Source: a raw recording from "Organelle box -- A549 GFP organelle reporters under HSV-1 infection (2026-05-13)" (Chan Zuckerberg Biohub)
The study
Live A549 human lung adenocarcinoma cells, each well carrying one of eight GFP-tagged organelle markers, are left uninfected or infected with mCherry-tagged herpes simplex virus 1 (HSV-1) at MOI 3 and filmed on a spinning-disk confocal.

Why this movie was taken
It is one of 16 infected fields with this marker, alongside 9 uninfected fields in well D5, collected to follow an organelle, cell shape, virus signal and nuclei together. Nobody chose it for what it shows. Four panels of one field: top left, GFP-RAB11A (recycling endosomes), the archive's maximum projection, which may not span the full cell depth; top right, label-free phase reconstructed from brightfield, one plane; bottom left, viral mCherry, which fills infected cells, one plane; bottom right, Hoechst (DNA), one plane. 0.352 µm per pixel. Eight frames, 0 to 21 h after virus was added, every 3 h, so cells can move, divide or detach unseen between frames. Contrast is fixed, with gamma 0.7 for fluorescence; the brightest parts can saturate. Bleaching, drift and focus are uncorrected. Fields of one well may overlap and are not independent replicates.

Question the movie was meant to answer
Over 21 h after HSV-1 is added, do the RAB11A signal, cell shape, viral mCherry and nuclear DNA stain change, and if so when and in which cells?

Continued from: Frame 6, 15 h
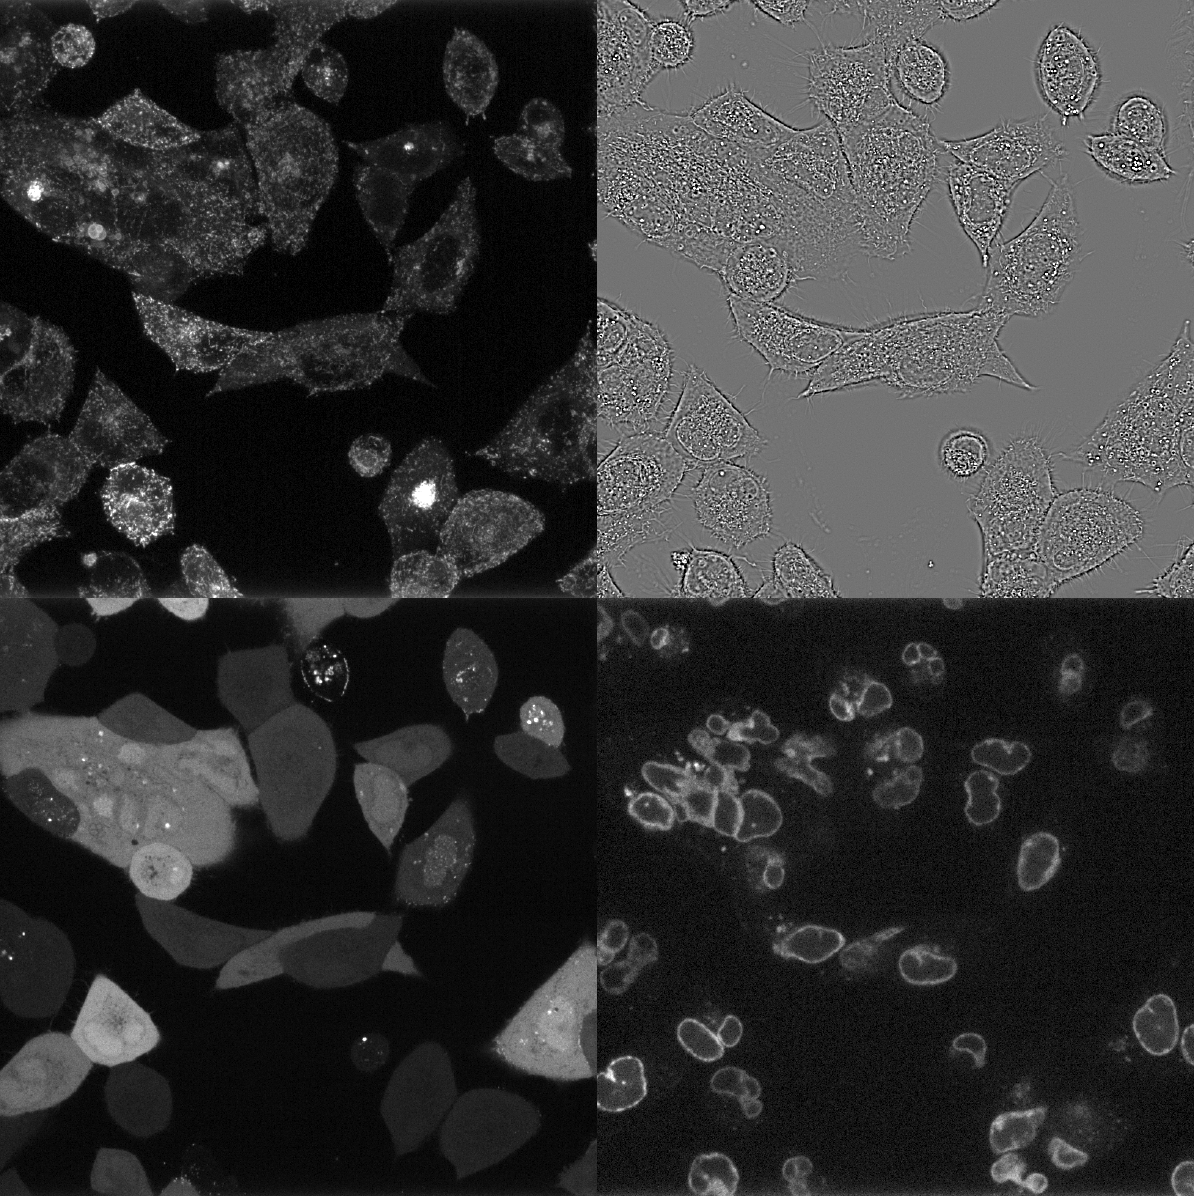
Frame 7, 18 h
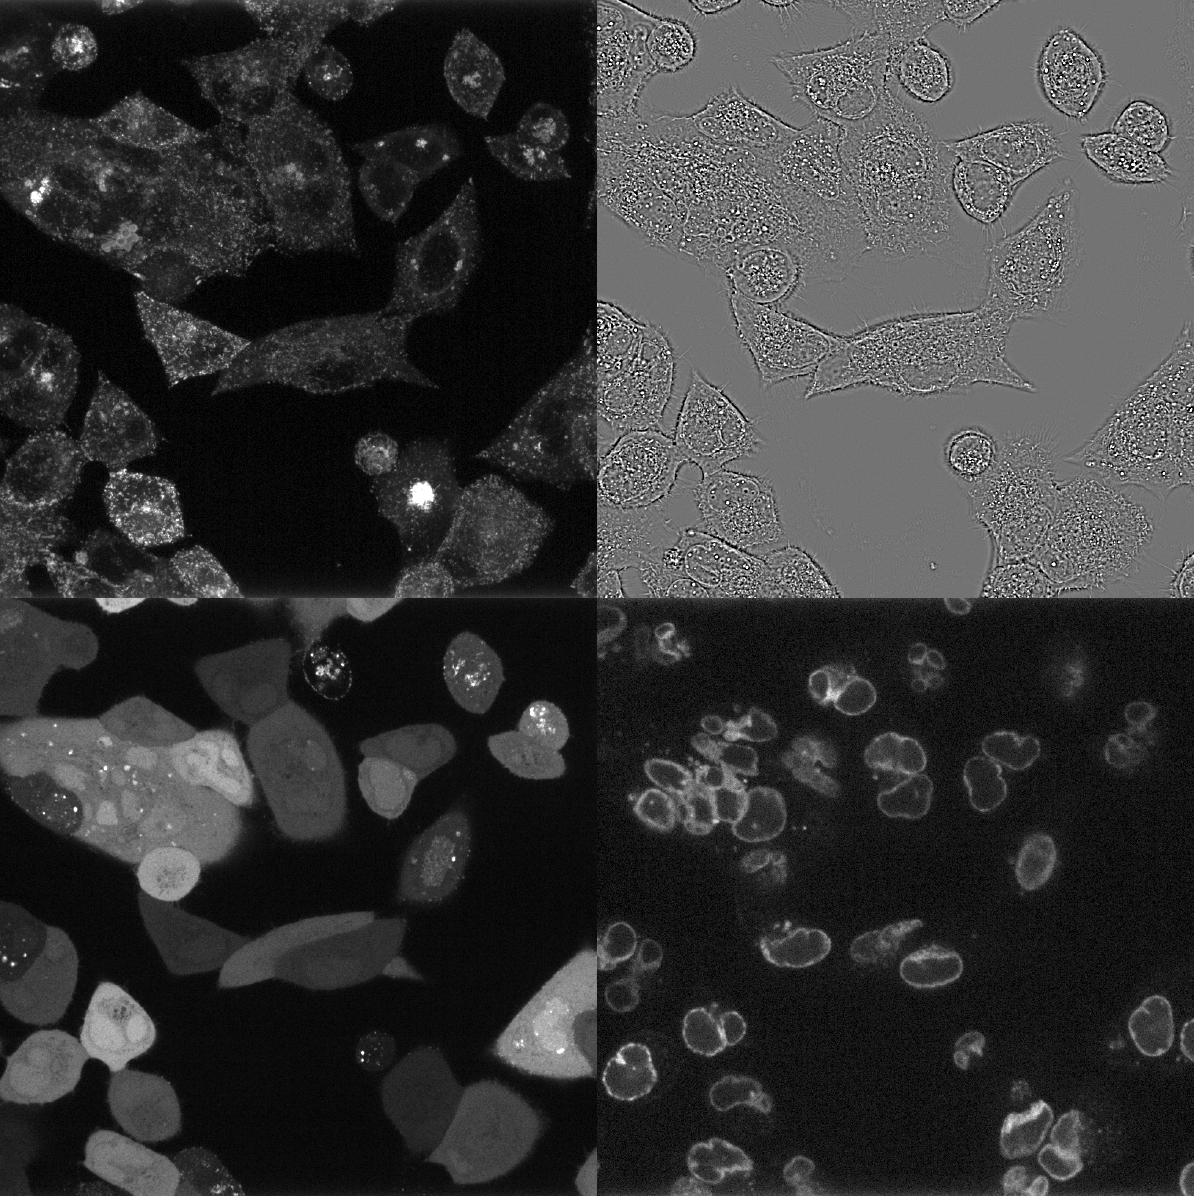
Late infection is gathering RAB11A membrane into discrete clumps in some cells. In the syncytium, the coarse rounded bodies have multiplied into a cluster of ring-like compartments near the lower nuclei, while fine puncta persist elsewhere. The most intense mass beside them belongs to the dim left neighbour, not to the syncytium. The large, binucleate right-side neighbour gains a juxtanuclear cluster. Redirected trafficking toward viral envelopment sites could do this, but so could stalled recycling or aggregated GFP-RAB11A. The response still varies: the upper paired cell keeps its main cluster and adds two separate spots, and the dim lower-right cell keeps its intense mass.

The cell attached to the syncytium's right end now outshines it by more than half across a clear border, which supports separate cytoplasms. At upper left, a rounded cell that had about half its neighbour's mCherry at 15 h now matches it with no step between them. That makes them fusion candidates, though contact with matched expression remains possible.

mCherry rises in several lower cells and coarse specks enlarge in the upper-right spindle cell. The triangular paired cell retracts its tail and rounds, whereas the bright-punctate lower-left cell becomes angular again. Rimmed nuclei persist without widespread collapse.

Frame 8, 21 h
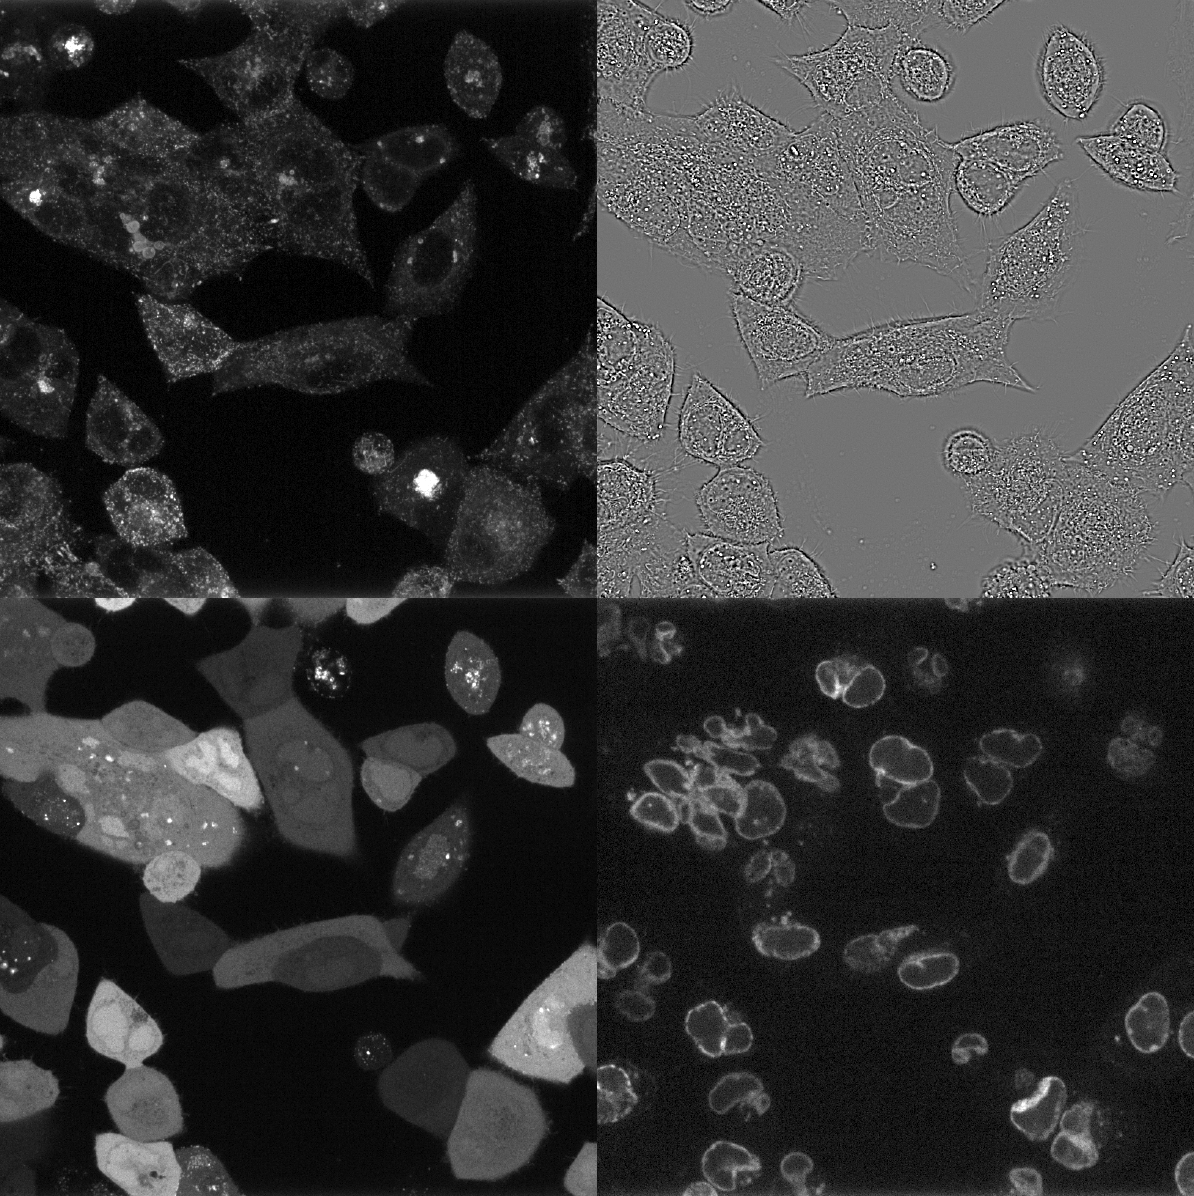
By 21 h infected cells are still remodelling their membranes rather than dying en masse: few visibly detach, and rimmed nuclei persist. The syncytium's nuclei stay in one contiguous cluster without packing tighter. Among them RAB11A forms a chain of rounded bodies and a looser cluster, while the compact bright mass at their left lies in the dimmer, still-bounded left neighbour. The rounded bodies may be swollen or clustered endosomes, though GFP-RAB11A aggregates could look similar. The rounded upper-left cell finishes condensing its puncta into one intense mass, yet many spread cells keep fine, dispersed puncta, so clumping remains cell-specific.

mCherry continues to rise in the syncytium's upper and right-end neighbours. The latter stays sharply bounded, as do the two overlapping spindle cells below, so contact does not guarantee fusion. The upper-left rounded cell shows an outline against its neighbour and is slightly brighter, as a thicker or separate cell would be, so fusion there stays unproven.

The round cell beneath the syncytium holds its mCherry level and still contains mCherry-poor spots, present since 12 h and possibly vacuoles or other organelles that exclude the reporter. It has not visibly degenerated. The binucleate neighbour spreads pointed corners, showing that late infection still permits adhesion.

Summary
HSV-1 takes over the nucleus to copy its genome and uses cytoplasmic membranes for its final envelope; RAB11 and endocytic recycling membrane are implicated in that step [PMC8262985]. At 0–3 h, cells formed flat islands with RAB11A puncta and some juxtanuclear hubs, without detectable mCherry. By 6 h, one multinucleate body, probably a syncytium, expressed mCherry; islands were separating and some nuclei carried DNA at their rims, consistent with replication compartments displacing chromatin [PMC6832731]. Expression spread unevenly through 9–12 h as rims became common and many cells contracted. Two further probable fusions followed, beside the syncytium by 12 h and in the lower-right island by 15 h. mCherry stood out in one nucleus at 9 h and in many later. RAB11A followed no single path: many cells kept dispersed puncta, coarse rounded bodies formed in the syncytium from 12 h, and intense masses formed in a lower-right cell and the syncytium's left neighbour by 15 h and an upper-left cell by 18–21 h. Most cells remained attached at 21 h, so extensive remodelling preceded any mass death.

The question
Yes, all four features change, and comparison with uninfected fields ties most of this to infection. mCherry appears by 6 h, mainly in the syncytium, is widespread by 12 h and still rises in many cells at 21 h. DNA rims begin by 6 h and are common from 9–12 h, including in mCherry-dim cells; they do not develop as a population in three uninfected fields. Cell coverage falls from about 78% of the field at 3 h to 50% at 12 h, with partial re-spreading afterwards, whereas uninfected cells spread to at least 95% and keep dividing. RAB11A redistribution starts at 9–12 h, is clearest at 15–21 h and is cell-specific; intense masses recur in two other infected fields but not in the controls. Median RAB11A signal within cells halves by 21 h, against about a quarter lost in controls, so bleaching explains only part of it; shape and expression may add. Hoechst dims about as much in controls, so that is not evidence of infection. The infected fields share one well, the controls another, and three-hour gaps blur onset times.

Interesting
First, one elongated nucleus was rimmed at 6 h while mCherry was barely detectable, then its cell became clearly positive. Replication probably precedes strong reporter signal; confidence is moderate, from one tracked cell. ICP8 or viral-DNA labelling with frequent mCherry imaging would test this.

Second, fusion was repeated but selective. Pairs of separate cells were replaced by single, evenly labelled cells at 9–12 h and 12–15 h, while most of the first syncytium's neighbours kept sharp mCherry borders to 21 h. Newly made viral glycoproteins could drive fusion only where membranes and receptors allow it; incoming virions or pre-existing multinucleation may contribute to the first body. Confidence is moderate in the later fusions and low in mechanism. Faster membrane imaging, mixed cytoplasmic dyes and glycoprotein-blocking antibodies could distinguish these.

Third, the brightest RAB11A masses at 15–21 h lay in comparatively mCherry-dim cells, so clumping does not simply track reporter level. They could be viral assembly membranes, stalled endosomes or GFP aggregates. The pattern is clear in a few cells; its meaning is uncertain. Transferrin chase, capsid staining, endogenous RAB11A staining and correlative electron microscopy would help.

